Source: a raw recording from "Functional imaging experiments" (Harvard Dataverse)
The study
Two-photon imaging of one mushroom body output neuron type (MBON03, MBON04 or MBON22) in each of 27 tethered flies, over five 5-min trials: alone, before, during, and 1 h and 2 h after a second fly enters. The alone trial is each fly's control.

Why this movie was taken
It is trial 3 of 5 (second fly just let into the arena) for one adult female Drosophila, head-fixed on an air-supported ball; group-housed is inferred from the label "gro". MBON04 (beta'2mp-bilateral) neurites express GCaMP6s and tdTomato. Three panels show one field: top, GCaMP6s (green, calcium); middle, GCaMP6s dF/F, black (0 or less) through purple and orange to pale yellow (2.5 or more), F0 being each pixel's 20th percentile, with dim pixels damped; bottom, tdTomato (magenta, calcium-insensitive). Single plane, 0.311 µm/pixel, orientation unknown; 300 frames, 1 s apart, each a mean of 8 raw frames, aligned on tdTomato and smoothed; edges filled by reflection. Focal drift, deformation and bleaching are uncorrected, so changes shared with tdTomato may not be calcium. The authors excluded the first minute (laser onset). No timed stimulus; walking and encounters are not shown.

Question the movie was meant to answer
Does calcium in MBON04 neurites change during this trial, when and where, and is any change independent of tdTomato?

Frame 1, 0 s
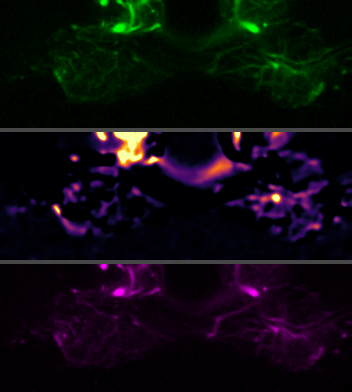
MBON04 is a mushroom body output neuron, one per hemisphere. In work on other flies it is glutamatergic, spreads sparse dendrites in the β'2mp zone of the mushroom body and sends dense axons to both hemispheres (PMC4273437). Kenyon cells supply acetylcholine to those dendrites, where dopamine adjusts synaptic strength, and other output neurons synapse directly onto its axon (PMC7909955). Depolarization opens calcium channels, so GCaMP6s brightens over about a second and decays more slowly, while tdTomato marks the same neurites regardless of activity. This trial asks whether calcium changes once a second fly has entered.

The labelled neurites form roughly mirror-image arbors: thick, bright processes near the midline, fine branches farther laterally, and a faint arc linking the two sides. The dense bilateral arbors would suit axons, but this plane cannot settle which parts are axon or dendrite.

At the start, dF/F is uneven. Thick medial neurites on one side reach the top of the scale, the commissural arc is moderately high, and a spot in the opposite lateral arbor is bright, whereas the bright medial swelling on that side sits near baseline. The arc is present in tdTomato too. Because F0 comes from the whole recording, these values could reflect activity, laser onset, or a plane unlike the one that set F0; one frame cannot tell.

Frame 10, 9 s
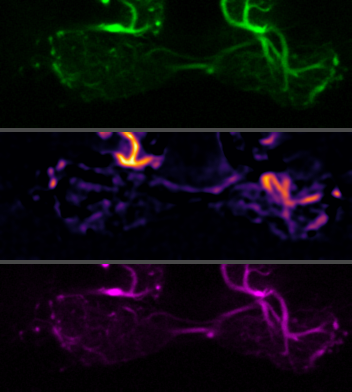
MBON04 probably shows a small calcium rise as scanning begins, before the brain moves. In an almost constant plane, GCaMP6s in the arbors brightens by about 10% within the first second while tdTomato does not, and then falls back by about 4 s. A similar first-second rise occurs in this fly's alone trial, so the laser switching on, through excitation or an effect on the indicator, explains it better than the second fly's entry.

From about 6 s a different slice of the arbor comes into focus and keeps shifting to 9 s. On the side opposite the hot medial neurites, thick branches appear, spreading from the medial swelling into the lateral arbor, and a stout process appears near the midline, all equally in tdTomato. Calcium cannot build neurites that fast, so the brain probably moved in depth, perhaps as the fly moved or strained, though behaviour is not shown.

The commissural arc's dF/F falls as a thinner crossing fibre replaces it, and its tdTomato fades in proportion. The newly bright branches also match new tdTomato structure. The uneven dF/F at the start therefore probably reflects, at least partly, a plane unlike the one that set F0.

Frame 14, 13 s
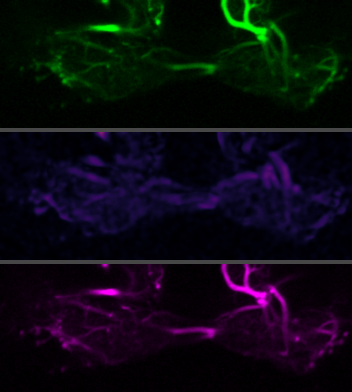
MBON04 still shows no calcium transient separable from movement. The brain appears to keep shifting in depth, in steps: one between 9 and 10 s, little change to 12 s, then another by 13 s. The hot medial neurite falls from the top of the dF/F scale to near baseline, but its tdTomato fades too, so it is leaving the plane rather than losing calcium. On the opposite side, the medial swelling and its thick branches brighten in both channels with little dF/F, while the fanning branches lose both dF/F and tdTomato. Fine lateral branches emerge in both channels on the side of the fading neurite.

By 13 s dF/F is low and fairly even across both arbors and the midline processes, so this plane probably lies close to the one that set F0, strengthening the movement reading of the early hot spots. The faint remaining elevation could be resting calcium above a low-percentile baseline, or less bleaching early on; it is not evidence of a response to the second fly.

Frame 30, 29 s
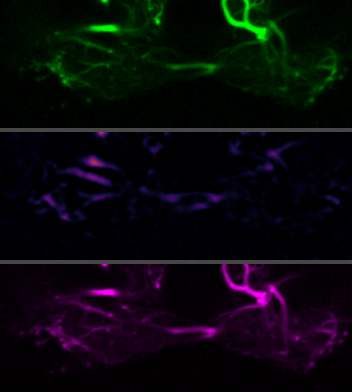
MBON04's calcium now probably settles: GCaMP6s falls gradually across both arbors while tdTomato falls far less. The diffuse dF/F filling the fine neurites persists to about 18 s, then drops, earlier on the side with the fanning lateral branches than on the side with the thick medial trunk, and is nearly gone by 29 s. Relative to tdTomato, GCaMP6s in the fine neurites falls by nearly a fifth over these 11 s. The oblique crossing fibre and the descending process beside the trunk dim in GCaMP6s, while their tdTomato stays much closer to its earlier level. This continues a decline from the start of scanning, and the same early fall occurs in this fly's alone trial. Laser-evoked excitation wearing off, or fast early GCaMP6s bleaching, is therefore likelier than a reaction to the second fly. It also lies within the excluded first minute.

The sharper patches are less convincing. The descending process and lateral branches on the trunk side brighten at 18 and 21 s, and weakly at 26 s, alternating with the midline fibres and opposite branches at 16, 24 and 29 s. Such switching between repeated patterns probably reflects small back-and-forth brain movement, not separate calcium events.

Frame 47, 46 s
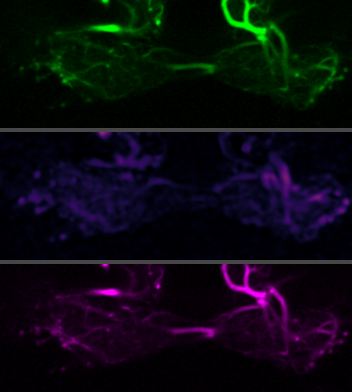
MBON04 probably shows its first calcium rise here. Between 43 and 46 s, GCaMP6s dF/F spreads through the fine neurites of both arbors, including beaded lateral endings, and strengthens in the descending process beside the trunk, while tdTomato shows no matching increase. The medial branch pattern at 46 s resembles that at 43 s, so a large focal shift is unlikely to explain it. A weaker diffuse rise at 35 s fades by 38 s.

Because both sides rise together within 3 s, Kenyon cells may be driving the pair in common, or the bilateral projections may carry one cell's activity to both arbors; this plane cannot separate these. The crossing fibre stays low in dF/F, perhaps from partial defocus. The rise is modest, lies in the excluded first minute, and cannot be tied to the second fly.

From 29 to 43 s, the sharp patches mostly alternate between two repeated patterns, as movement would produce. The new rise also makes bleaching alone a poorer account of the earlier decline.

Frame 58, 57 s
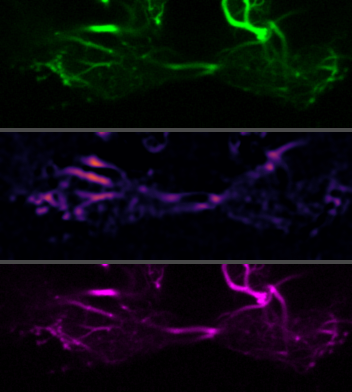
MBON04's bilateral calcium rise peaks at about 47 s and then subsides only partly. In the fine neurites GCaMP6s relative to tdTomato reaches about 35% above its level just before the rise on the side with the fanning branches and about 25% above on the trunk side. Because brain movement returns the same branches to focus, similar planes can be compared: from 46 to 53 s GCaMP6s falls by about 10 to 15% while tdTomato changes little. The loss is clearer in the arbor with the fanning branches; between 48 and 55 s the trunk side hardly falls at all.

A small rebound follows at 55 to 56 s on both sides, and at 57 s the signal is still some 15 to 20% above where it began. The bout therefore outlasts 10 s. A second, weaker spell of synaptic input could sustain it, as GCaMP6s alone would be expected to decay faster, and bleaching cannot raise the signal.

The sharp patches at 50 and 57 s are nearly identical: fanning branches, lateral endings, the crossing fibres and a thin process beside the trunk. These branches also sharpen in tdTomato, so the repeat is probably movement, not two calcium events. All this still lies within the excluded minute.

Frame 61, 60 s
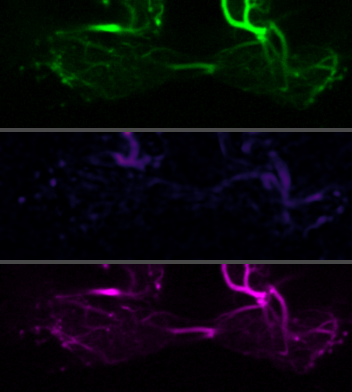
MBON04 ends the excluded first minute with calcium low across both arbors and no event separable from movement. The brain shifts back in depth, mostly between 57 and 59 s: the fanning branches and their lateral endings lose dF/F while fading or blurring in tdTomato. A curved process near the midline on that side, and the descending processes and lateral branches on the trunk side, emerge in both channels. The largest drop, on the fanning branches, takes about 1 s, fast for GCaMP6s decay and easier to explain by branches leaving focus.

Fine neurites keep a faint diffuse dF/F at 58 and 59 s that is almost gone at 60 s. This could be the last of a mildly raised calcium level, but it is too weak and plane-dependent to count as activity. Thick medial neurites stay bright in both channels with little dF/F, so their brightness reflects mainly indicator and neurite size. MBON04 therefore appears near rest as the analysed period begins, with no sustained response to the second fly so far.

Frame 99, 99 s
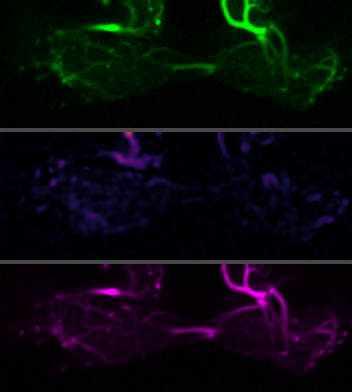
MBON04 stays close to rest to 79 s, then probably shows its first clear calcium rise of the analysed period at 80 to 81 s. Diffuse dF/F fills the fine neurites of both arbors within about 1 s; GCaMP6s relative to tdTomato jumps by about 20% on the side with the fanning branches and 15% on the trunk side. It fades to baseline by 86 s. Compared with quiet frames in nearly the same plane, tdTomato differs by only about 3%, so brain movement cannot account for it. The abrupt onset and slower decay suit a short burst of synaptic input reported by GCaMP6s.

A second rise begins at 98 s and is clear at 99 s, again stronger on the side with the fanning branches, while tdTomato shows no matching increase. At 92 s the plane was nearly the same but the fine neurites were almost dark. Stronger Kenyon cell input to one cell could produce the asymmetry, as could synapses that other output neurons make on MBON04's axon (PMC7909955).

The sharp signal at 73 s, in the curved medial process, lateral endings and trunk-side branches, is less convincing, because the curved process strengthens equally in tdTomato. Neither rise can be tied to the second fly.

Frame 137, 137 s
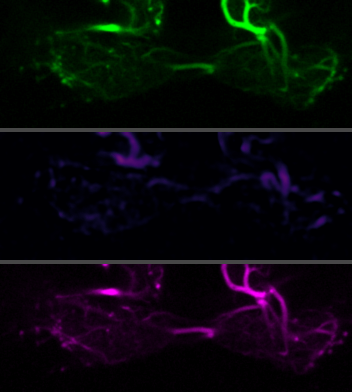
MBON04 probably shows a second sharp bilateral calcium rise at 127 to 128 s, after falling to near rest at 118 to 124 s. Within 2 s, GCaMP6s relative to tdTomato climbs by about a third in the fine neurites of both arbors. It then fades gradually: the trunk side has mostly recovered by 133 s, while the side with the fanning branches is still visibly raised at 135 s and keeps a weak trace at 137 s. Quiet frames in nearly the same plane differ little in tdTomato, so focus cannot explain it, and recovery from near darkness argues against bleaching. A burst of input shared by both cells could start the rise, with input to one side lasting longer or calcium there clearing more slowly.

The rise that began at 98 s peaks again near 101 s on the fanning-branch side, then wanes unevenly over the next 15 s. The curved medial process strengthens at 125 and 126 s, just before the new rise, together with its tdTomato, so the brain probably moved as the event began. A movement by the fly could accompany the input, though behaviour is not shown. The sharp branches at 112 s also strengthen in tdTomato and are probably mainly movement. Nothing here can be tied to the second fly.

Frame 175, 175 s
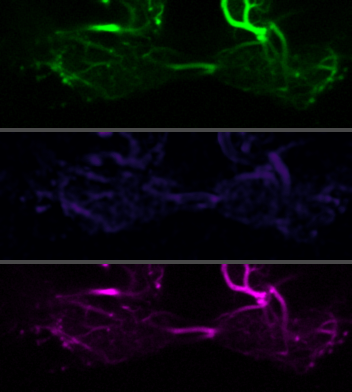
MBON04 passes from rest into a series of modest calcium rises here. The trace left at 137 s fades until the fine neurites are nearly dark from 145 to 152 s. At 153 to 155 s diffuse dF/F returns within about 2 s, by about 20% of GCaMP6s relative to tdTomato on the side with the fanning branches and 10% on the trunk side, and is mostly gone by 157 s. Near 160 s it returns first and more strongly on the trunk side, then fills both arbors, with another peak at 166 s. After a dip at 169 s, a low plateau lasts from 170 to 175 s, roughly equal on the two sides.

Quiet frames in nearly the same planes show about 15 to 25% less GCaMP6s with tdTomato within about 3%, so most of each rise is probably calcium. The leading side differs between rises, which would fit each hemisphere's MBON04 receiving partly separate input, although a slightly tilted plane could also contribute.

The curved medial process flares at 157 s and weakly at 169 s in both channels, and the fanning branches sharpen at 175 s; these are probably brain movements. The rises recur without a timed stimulus and cannot be tied to the second fly.

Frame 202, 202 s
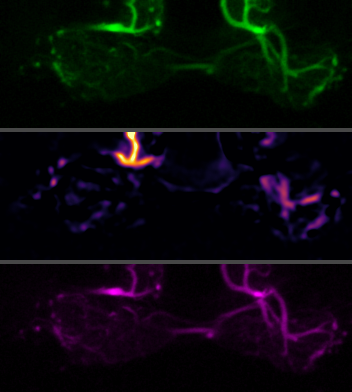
MBON04 probably shows one brief bilateral calcium rise here, at 184 to 186 s. Diffuse dF/F fills the fine neurites of both arbors, with GCaMP6s up by about 17% relative to tdTomato on each side within 2 s, and it is gone by 188 s. At 185 s the curved medial process has already faded again, and quiet frames in a similar plane have nearly the same tdTomato, so the rise outlasts the brain movement that accompanies its onset at 184 s. A short burst of input common to both cells could produce it. The plateau seen to 175 s has meanwhile waned by about 180 s.

The far brighter dF/F at 202 s, where the curved process reaches the top of the scale, is mainly movement. That process and the trunk-side descending processes emerge strongly in tdTomato, while the thick medial trunk and fanning branches fade in both channels. Because F0 comes from frames when the curved process is mostly out of focus, its return gives a large dF/F. The fine neurites may be slightly raised from 200 s, but too little to separate from the shift.

Between these times the fanning branches and crossing fibres come and go in both channels, so the brain probably moves back and forth.

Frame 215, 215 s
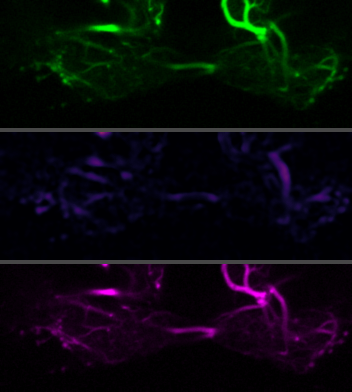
MBON04 probably shows a brief bilateral calcium rise here, beginning abruptly between 208 and 209 s. Diffuse dF/F fills the fine neurites of both arbors at 209 s, with GCaMP6s relative to tdTomato up by about 15 to 20% on both sides within 1 s. tdTomato shows nearly the same branches without a matching increase, and the curved medial process does not dim at the peak, so focus is a poor explanation. Both arbors jump together, as they would if the two cells share input or if each cell's bilateral axon carries its activity to both sides.

The decay is slower than the onset: the signal falls in about 2 s to a weaker level, holds there to 213 s, and is near its starting level by 216 s. GCaMP6s unbinding, with some continuing input, could produce this tail. A faint trunk-side signal at 205 to 206 s is gone by 207 s, so it does not lead into the rise.

The sharper changes on either side are probably brain movement. From 202 to 204 s the curved process loses dF/F as its tdTomato fades. Between 213 and 215 s it almost disappears while the fanning branches emerge in both channels. Nothing ties the rise to the second fly.

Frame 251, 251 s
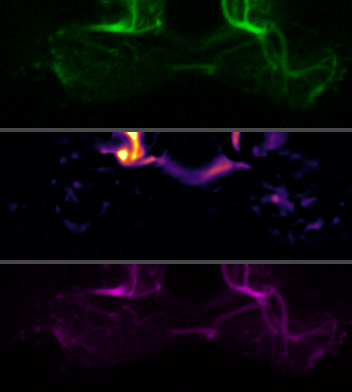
MBON04 probably shows another bilateral calcium rise here, peaking at 230 to 231 s. Diffuse dF/F fills the fine neurites of both arbors; GCaMP6s relative to tdTomato climbs about 30% above its 223 s level on the side with the fanning branches and about a quarter on the trunk side. tdTomato differs by only about 2% between those times. The signal falls within 2 s of the peak but stays moderately raised to about 243 s, so weaker input may continue, and nears its earlier level by 245 to 248 s. Input shared by the two cells could drive both sides.

The sharper changes are mainly movement. By 238 s the fanning branches and paired crossing fibres brighten and remain in focus in both channels for several seconds.

By 251 s the brain has moved much further. On the fanning-branch side, a thick medial neurite emerges in both channels at the top of the dF/F scale, while the opposite medial trunk dims in both. The commissural arc returns with about three times its tdTomato of a second earlier, so focus explains most of its dF/F. The fine neurites show no extra GCaMP6s relative to tdTomato. The medial pattern partly resembles that at 0 s, which supports a rarely sampled plane as the main cause of those hot spots.

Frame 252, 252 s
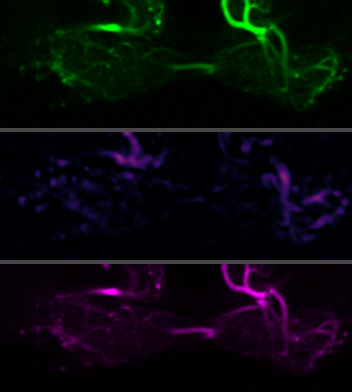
MBON04 leaves the rare plane of 251 s within 1 s, probably because the brain moves back in depth, not because calcium is suddenly cleared. The medial neurite that was at the top of the dF/F scale drops to a modest level as its vertical process fades in tdTomato too. Meanwhile, the opposite medial trunk and the midline crossing fibre brighten in both channels with little dF/F, as expected if they re-enter a plane that F0 sampled often.

The commissural arc vanishes from dF/F in the same step as its tdTomato falls to about a third, so its brightness at 251 s came mainly from being in focus. GCaMP6s decay could contribute to a drop, but it cannot sharpen other neurites in tdTomato at the same moment.

The trunk-side descending process and lateral endings keep moderate dF/F, but they also sharpen in tdTomato. In the fine neurites GCaMP6s is about 10% higher relative to tdTomato than at 251 s. Across so large a shift this cannot be read securely as calcium, so no rise, and no response to the second fly, can be separated from movement.

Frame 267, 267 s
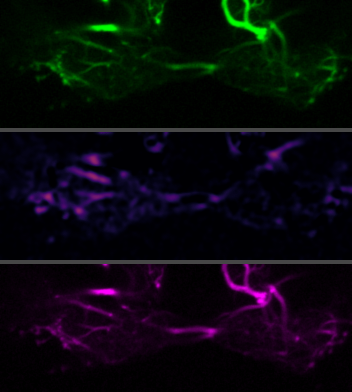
MBON04's calcium probably begins to climb here, after a low point at 257 to 258 s when both arbors are nearly dark. Diffuse dF/F appears in the fine neurites on both sides at 261 to 262 s, dips, and returns by 266 to 267 s, mainly in the fanning-branch arbor. By then GCaMP6s relative to tdTomato is about 20% above its 258 s level on that side and somewhat over 10% on the trunk side. Frames in similar planes differ little in tdTomato at 262 s, so part of this is probably calcium, perhaps repeated short bouts of Kenyon cell or other input that favour one cell.

Movement still shapes the sharper structures. The curved medial process and trunk-side descending processes strengthen at 255 s, the recurring pattern seen at 202 s, and fade by 257 s in both channels. From 259 s the fanning branches emerge, and by 267 s they, their lateral endings and the crossing fibres are clearly raised in dF/F; they also sharpen in tdTomato. The rise so far is modest, uneven and cannot be tied to the second fly.

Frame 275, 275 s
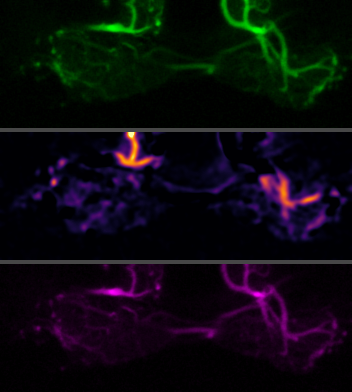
MBON04 now enters a strong bilateral calcium rise, higher than any earlier one in the fine neurites. Diffuse dF/F is faint at 268 s, fills both arbors by 270 to 271 s, and stays high to 274 s; GCaMP6s relative to tdTomato reaches about 45% above its 258 s low on the fanning-branch side and 35% on the trunk side, and loses only a few percent by 274 s. Quiet frames in a similar plane have almost the same tdTomato, and at 272 s the fine neurites exceed their 267 s level by nearly 20%. Input shared by both cells probably arrives for several seconds, since GCaMP6s holds its level instead of decaying away.

The much larger dF/F at 275 s is mainly brain movement. The curved medial process and trunk-side descending processes emerge in both channels as the fanning branches and thick medial trunk fade, repeating the pattern at 202 and 255 s. The fine neurites nevertheless keep their high GCaMP6s relative to tdTomato: the plane closely resembles that at 202 s, yet they are about a fifth brighter in GCaMP6s with equal tdTomato. Calcium therefore probably stays raised through the movement. Nothing ties the rise to the second fly.

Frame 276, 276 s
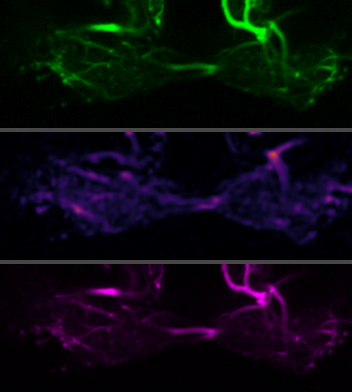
MBON04's raised calcium probably persists while the brain moves back in depth within 1 s. Diffuse dF/F fills the fine neurites of both arbors and extends into the crossing fibres. It appears more even than at 275 s, but GCaMP6s relative to tdTomato is almost the same as at 274 and 275 s on both sides. The cells therefore have not started a new rise; the one that built up by 270 s is continuing, presumably because synaptic input continues.

The sharp structures change for a different reason. The curved medial process and the trunk-side descending process and lateral branch fall from near the top of the dF/F scale while fading in tdTomato. Meanwhile the thick medial trunk, crossing fibre and fanning branches brighten in both channels. These opposite changes point to focus rather than calcium clearance, which GCaMP6s would report more slowly.

Seeing the same diffuse level before, during and after a large shift strengthens the reading that it is calcium, since movement alone would have changed it.

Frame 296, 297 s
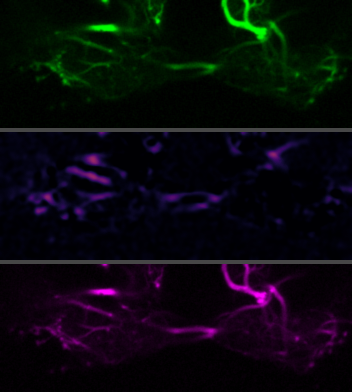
MBON04 keeps its calcium raised for most of this interval, then lets it fall quickly. Diffuse dF/F in both arbors wavers but does not clear: GCaMP6s relative to tdTomato dips to its lowest near 283 s, still well above the level at 258 s, then climbs to a second crest at 289 to 292 s, stronger on the side with the fanning branches and about as high there as at 270 s. Continuing input that waxes and wanes, shared by both cells but greater on one side, could sustain this. The dim diffuse signal in some frames partly reflects small changes of plane.

The fall is strong evidence that this was calcium. Between 294 and 297 s the fanning branches keep almost the same sharp pattern and tdTomato barely changes, yet GCaMP6s in the fine neurites drops by about 15% on both sides and the diffuse signal almost disappears. Bleaching could not follow a renewed rise so abruptly.

At 279 s the curved process briefly strengthens while the fanning branches fade, probably movement. Taken from its first strong rise at 269 s, the bout lasts about 25 s. Nothing in the movie shows whether an encounter, the fly's own behaviour or spontaneous activity drove it.

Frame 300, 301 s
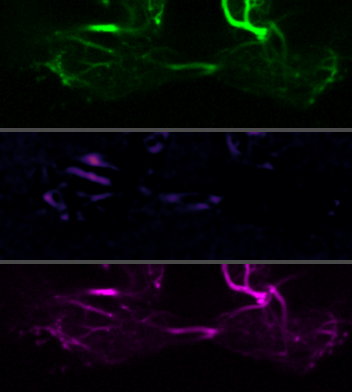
MBON04 ends the trial with calcium settling back to rest, completing the fall from the crest at 289 to 292 s. From 297 to 301 s the last diffuse dF/F in the fine neurites disappears, with GCaMP6s dropping about a further 15% on both sides while tdTomato changes by about 1%. The lateral endings lose most of their dF/F, and the process descending beside the thick trunk dims in GCaMP6s while its tdTomato stays almost the same. Less synaptic input, with calcium being cleared and GCaMP6s unbinding over seconds, could explain this; bleaching alone would probably be slower.

The fanning branches strengthen slightly at 299 s and weaken at 300 s, too briefly to call an event. Their remaining dF/F probably reflects the plane, since the fine neurites around them are dark.

Across this trial, MBON04 shows repeated modest calcium rises lasting seconds and, near the end, one bout of about 25 s that is larger and longer. Both arbors take part, amid much brain movement, and calcium returns to its resting level by the last frame, so none of it is a lasting shift. The movie does not show what drove it.

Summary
MBON04 has sparse dendrites in the β'2mp zone, where Kenyon cells excite it and dopamine adjusts synaptic strength, and dense axons in both hemispheres (PMC4273437); other output neurons also synapse on its axon (PMC7909955). GCaMP6s reports the calcium that enters when it depolarizes; tdTomato marks its neurites regardless of activity. GCaMP6s rose about 10% in the first second, then fell to about 42 s, much as in this fly's other trials, so laser onset probably explains it. Bilateral rises in the fine neurites then peaked near 47, 80, 99–101, 128, 154, 160–175, 185, 209 and 230 s, most fading within seconds. The largest began to build at about 260 s, stayed high from 269 to 294 s with crests at 270 and 290 s, and was gone by 301 s. The most intense dF/F patches (0–9, 202, 251 and 275 s) came with matching tdTomato changes, so they mainly reflect the brain moving in depth.

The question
Calcium in MBON04 probably does change: repeatedly, in the fine neurites of both arbors, and largely independently of tdTomato. In quiet frames of closely similar plane, GCaMP6s was about 15–35% lower than at most rises and about 30% lower than at the late crests, while tdTomato differed by only a few percent. Small focal shifts may still change the size of each rise. Bleaching cannot explain the rises: tdTomato declined only slowly, by about a tenth after the first minute, while GCaMP6s rose and fell within seconds. The alone and waiting-room trials of this fly show similar rises at a similar rate, so their presence is not evidence of a response to the second fly. The late bout is longer and larger than any in its other four trials, but this is one fly without encounter times, so its cause is unknown.

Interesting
1. The two arbors rise together almost second by second. Fine neurites and the process descending beside the trunk change most; the thick trunk changes by roughly 10–15% and the opposite medial swelling hardly at all, though display saturation hides some of this. Shared input, or bilateral axons carrying each cell's activity to both sides, could explain the pairing, and small volume could make fine neurites more sensitive. Fairly confident about the pattern, not its cause. Single-cell labelling with fast volumetric imaging would test it.

2. Some rises are unequal: stronger on the fanning-branch side at 99, 128 and 290 s, and on the trunk side near 160 s. Separate Kenyon cell, dopamine or axo-axonic input to each cell could do this, though a tilted plane could mimic it. Low confidence. Imaging both whole arbors alongside those inputs would test it.

3. Some rises, as at 128 and 184 s, begin close to a brain movement. Walking or straining could accompany MBON04 activity, since activating MBON04 together with two other output neurons slows walking in other flies (PMC10945696). A guess. Synchronised behaviour video and z-tracking would show whether movement, or contact with the second fly, precedes the rises and especially the late bout.

